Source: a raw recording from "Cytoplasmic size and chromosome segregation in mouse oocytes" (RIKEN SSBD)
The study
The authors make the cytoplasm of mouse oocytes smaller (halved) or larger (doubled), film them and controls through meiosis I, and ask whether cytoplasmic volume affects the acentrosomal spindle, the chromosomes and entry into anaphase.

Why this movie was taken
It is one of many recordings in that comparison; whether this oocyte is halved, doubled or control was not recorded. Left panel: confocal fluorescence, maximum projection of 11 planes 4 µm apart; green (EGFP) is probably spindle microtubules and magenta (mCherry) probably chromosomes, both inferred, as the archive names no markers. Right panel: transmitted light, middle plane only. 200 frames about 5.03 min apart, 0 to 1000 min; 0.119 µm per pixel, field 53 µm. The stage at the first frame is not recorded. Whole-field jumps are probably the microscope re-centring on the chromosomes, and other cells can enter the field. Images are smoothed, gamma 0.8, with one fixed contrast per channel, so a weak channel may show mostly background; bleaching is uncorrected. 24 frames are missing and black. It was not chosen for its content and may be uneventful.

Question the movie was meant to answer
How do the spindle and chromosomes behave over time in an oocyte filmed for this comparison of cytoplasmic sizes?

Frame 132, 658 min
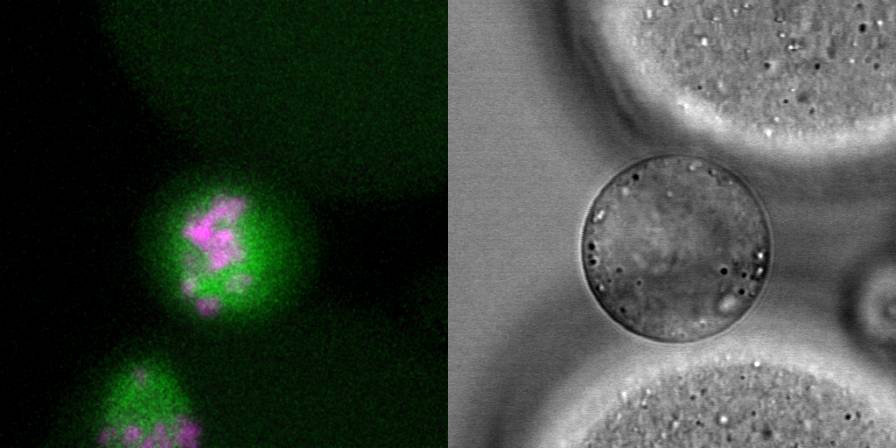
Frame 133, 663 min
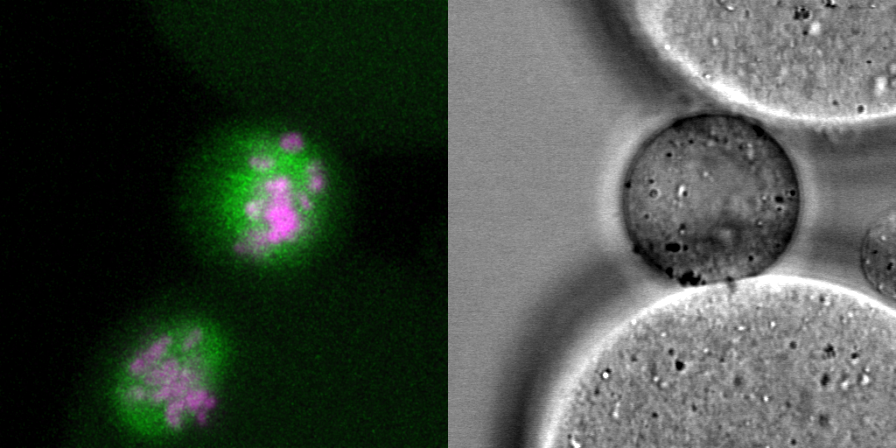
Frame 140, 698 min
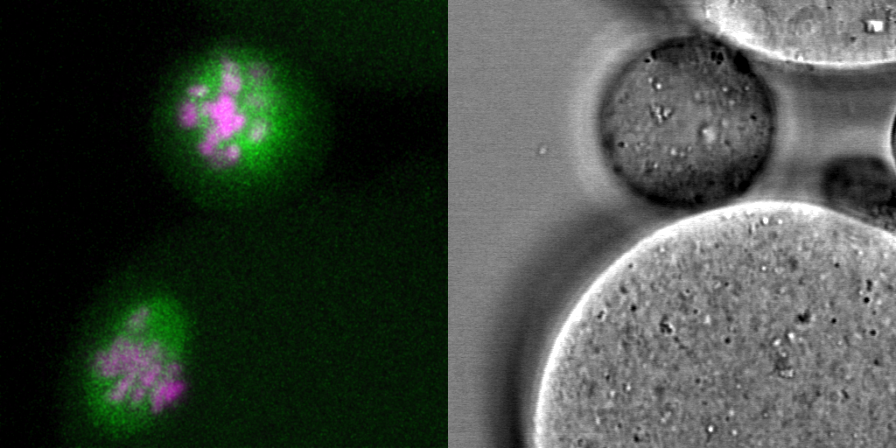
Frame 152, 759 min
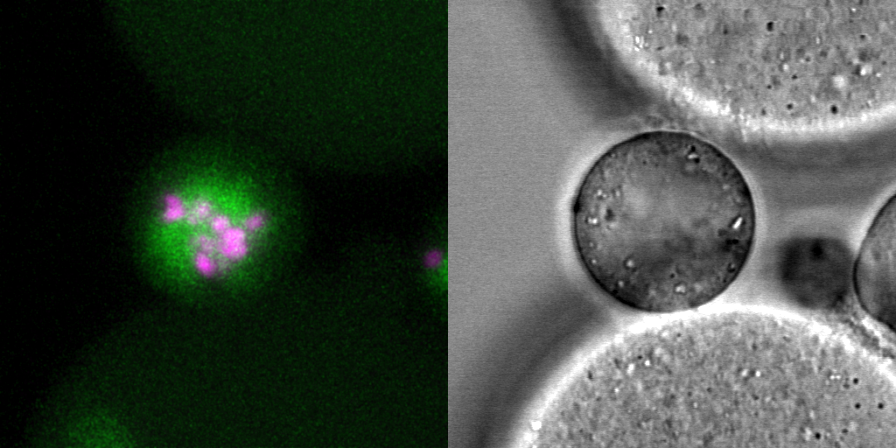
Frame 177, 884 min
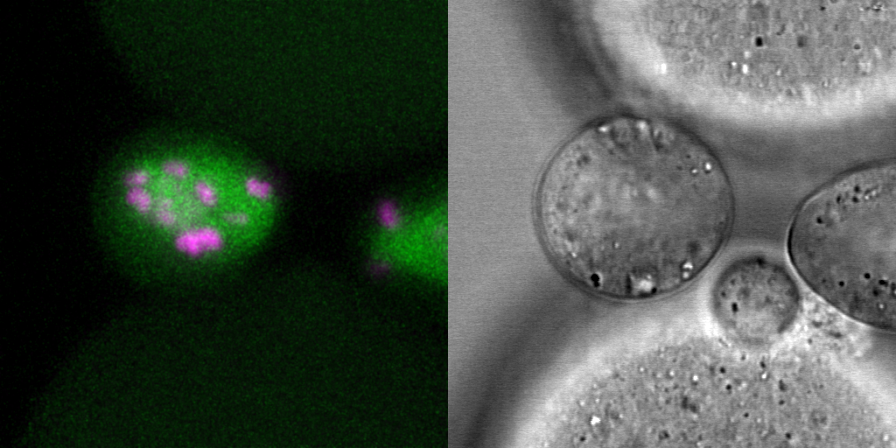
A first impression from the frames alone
The small cell's microtubule mass and chromosome spread lengthen abruptly within about 10 min, with no division. Seen: after more than three hours as a rounded mass (about 13 by 12 µm at 759 min), the reporter is about 19 by 11 µm at 769 min. The chromosomes spread along it, and the mass stays 18-21 µm long to 834 min while its axis swings. No furrow forms. Inference: this could be delayed bipolarisation, or an anaphase-B-like elongation or loss of cohesion (cohesion fatigue) without cytokinesis. The several changes of axis make a pure viewing-angle effect less likely but do not exclude it.

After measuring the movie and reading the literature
Small cell's round spindle suddenly becomes long
In one small cell, probably a polar body from a neighbouring egg, a microtubule mass that looked round for three hours appears long and thin ten minutes later, its clumped chromosomes spread along it, and the cell is not seen to divide.

When an egg completes its first meiotic division it casts off a polar body with half the chromosomes. The small cell here, about 22 µm wide with condensed chromosomes on a microtubule mass, is most likely one from a neighbouring oocyte; the filmed oocyte's own is beside it at frames 113-118. Its birth was not filmed, so this is inferred.

The decisive test, true length in the original z-stacks, cannot be run. This is one event in one cell, and 0 of 1 testable polar bodies in three other movies repeated it.

The projected measurement holds. In 31 of 31 usable frames from 119 to 152 the green mass is at most 14.8 µm long (mean 13.6). At frame 154, 10 min after frame 152, it is 18.9 µm, and it stays 18.6-20.4 to frame 167. The step appears at all seven thresholds, and in-focus earlier frames are equally short. Frame 153 is black, so the speed is only bracketed. Totals and surroundings match, and no furrow forms. The chromosome lengthening is weaker, as their span had already reached 17.5 µm at frame 136; the clearer change is from a bright clump to a looser set.

Viewing angle is the serious rival, at about 20%. The images are maximum projections of 4 µm planes, the same mass looks round again later (12.5 µm, frames 182-183), and a polar body in another movie changes projected length by 5-6 µm in one frame. Two things favour a real change: the round state lasted 31 usable frames against a longest later run of 5, and when the chromosome band was edge-on only 11.6-12.8 µm of green lay across it. A third is weaker. Later frames of equal length have looser, dimmer chromosomes, but they are 8 frames in 3 episodes, magenta was partly saturated earlier, and the off-centre measure did not separate the two periods.

I favour late lengthening, probably bipolarisation, at about 60%, over an anaphase-like event or cohesion loss (15%): a group stays mid-spindle at frames 162-166, two equal masses never form, and chromosomes stay condensed. Cause and mechanism are untested.

The one followable polar body elsewhere had a long, disordered spindle from its first measurement and did not complete division, so the long state itself may be ordinary. Sphere-to-bipolar lengthening is well described in oocytes (PMC12457643). What may be new is its late, sudden form in a probable polar body. The source paper's full text was not available.

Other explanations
(a) Viewing angle only, a long spindle turning from end-on to side-on: about 20%. The maximum projection of 4 µm planes could produce the length step. FOR: later round views are as short (12.5 µm, frames 182-183) and nearly as bright (0.61 v 0.63); brightness falls with projected length (r=-0.67); the other4 polar body changes by 5-6 µm in one frame (20.9 to 15.0, then 21.7, frames 127-129), probably by tilt or bending. AGAINST: 31 consecutive short usable frames, edge-on bands, and brighter, more clumped chromosomes before the step at matched length.
(b) Anaphase-II-like elongation or cohesion fatigue without cytokinesis: about 15%. FOR: clusters near both ends, looser bodies. AGAINST: a group stays mid-spindle, no two equal masses, no furrow, chromosomes stay condensed to 1000 min. Chromatids cannot be counted (8-15 maxima for an expected 20 dyads or 40 chromatids).
(c) Dying or squeezed cell: about 4%; outline stays round.
(d) Swap, splice or display artefact: about 1%; signal totals and surroundings match, and absolute thresholds show the step.

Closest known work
Nearest opened: PMC12457643 (passages). In mouse oocyte meiosis I an apolar spherical spindle elongates into a bipolar one by KIF11, measured in 3D. Same: sphere-to-elongated change, probably the same reporters (EGFP-MAP4, H2B-mCherry). Differs: gradual, in whole oocytes in meiosis I. Left as new: the setting, a probable polar body hours after extrusion, and the sudden timing, in one cell and in projection only. PMC12214816 (opened, passages): MPS1 inhibition under proTAME delays ball-to-barrel bipolarisation, and reversine alone gives premature anaphase elongation; drug-treated oocytes. PMC7253481 (opened, passages): kinetochore-dependent bipolarisation in meiosis I, kinetochore-independent routes in meiosis II cytoplasm; oocytes. PMC6680117 (not opened; abstract): 3D chromosome dynamics in meiosis II oocytes. PMC3179692 (not opened; abstract): polar bodies described as designed for apoptosis. Polar-body searches returned no live account of a polar-body spindle lengthening.

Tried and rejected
Rotation-matched correlation of chromosome patterns to prove tumbling before the step: 0.87-0.90 at every lag, dominated by a smooth blob, uninformative. Block resampling gave 0 at all block sizes, but no later short run exceeds 5 frames, so it is bounded by the data and not used. Chromosome off-centre distance as evidence of a state change: dropped, because the earliest block equals the later values. First segmentation script failed. The right-hand neighbour looks like a long spindle in a pear-shaped cell (frames 164-192) but is cut by the field edge and was not measured. Chromatid counting rejected because bodies merge in projection.

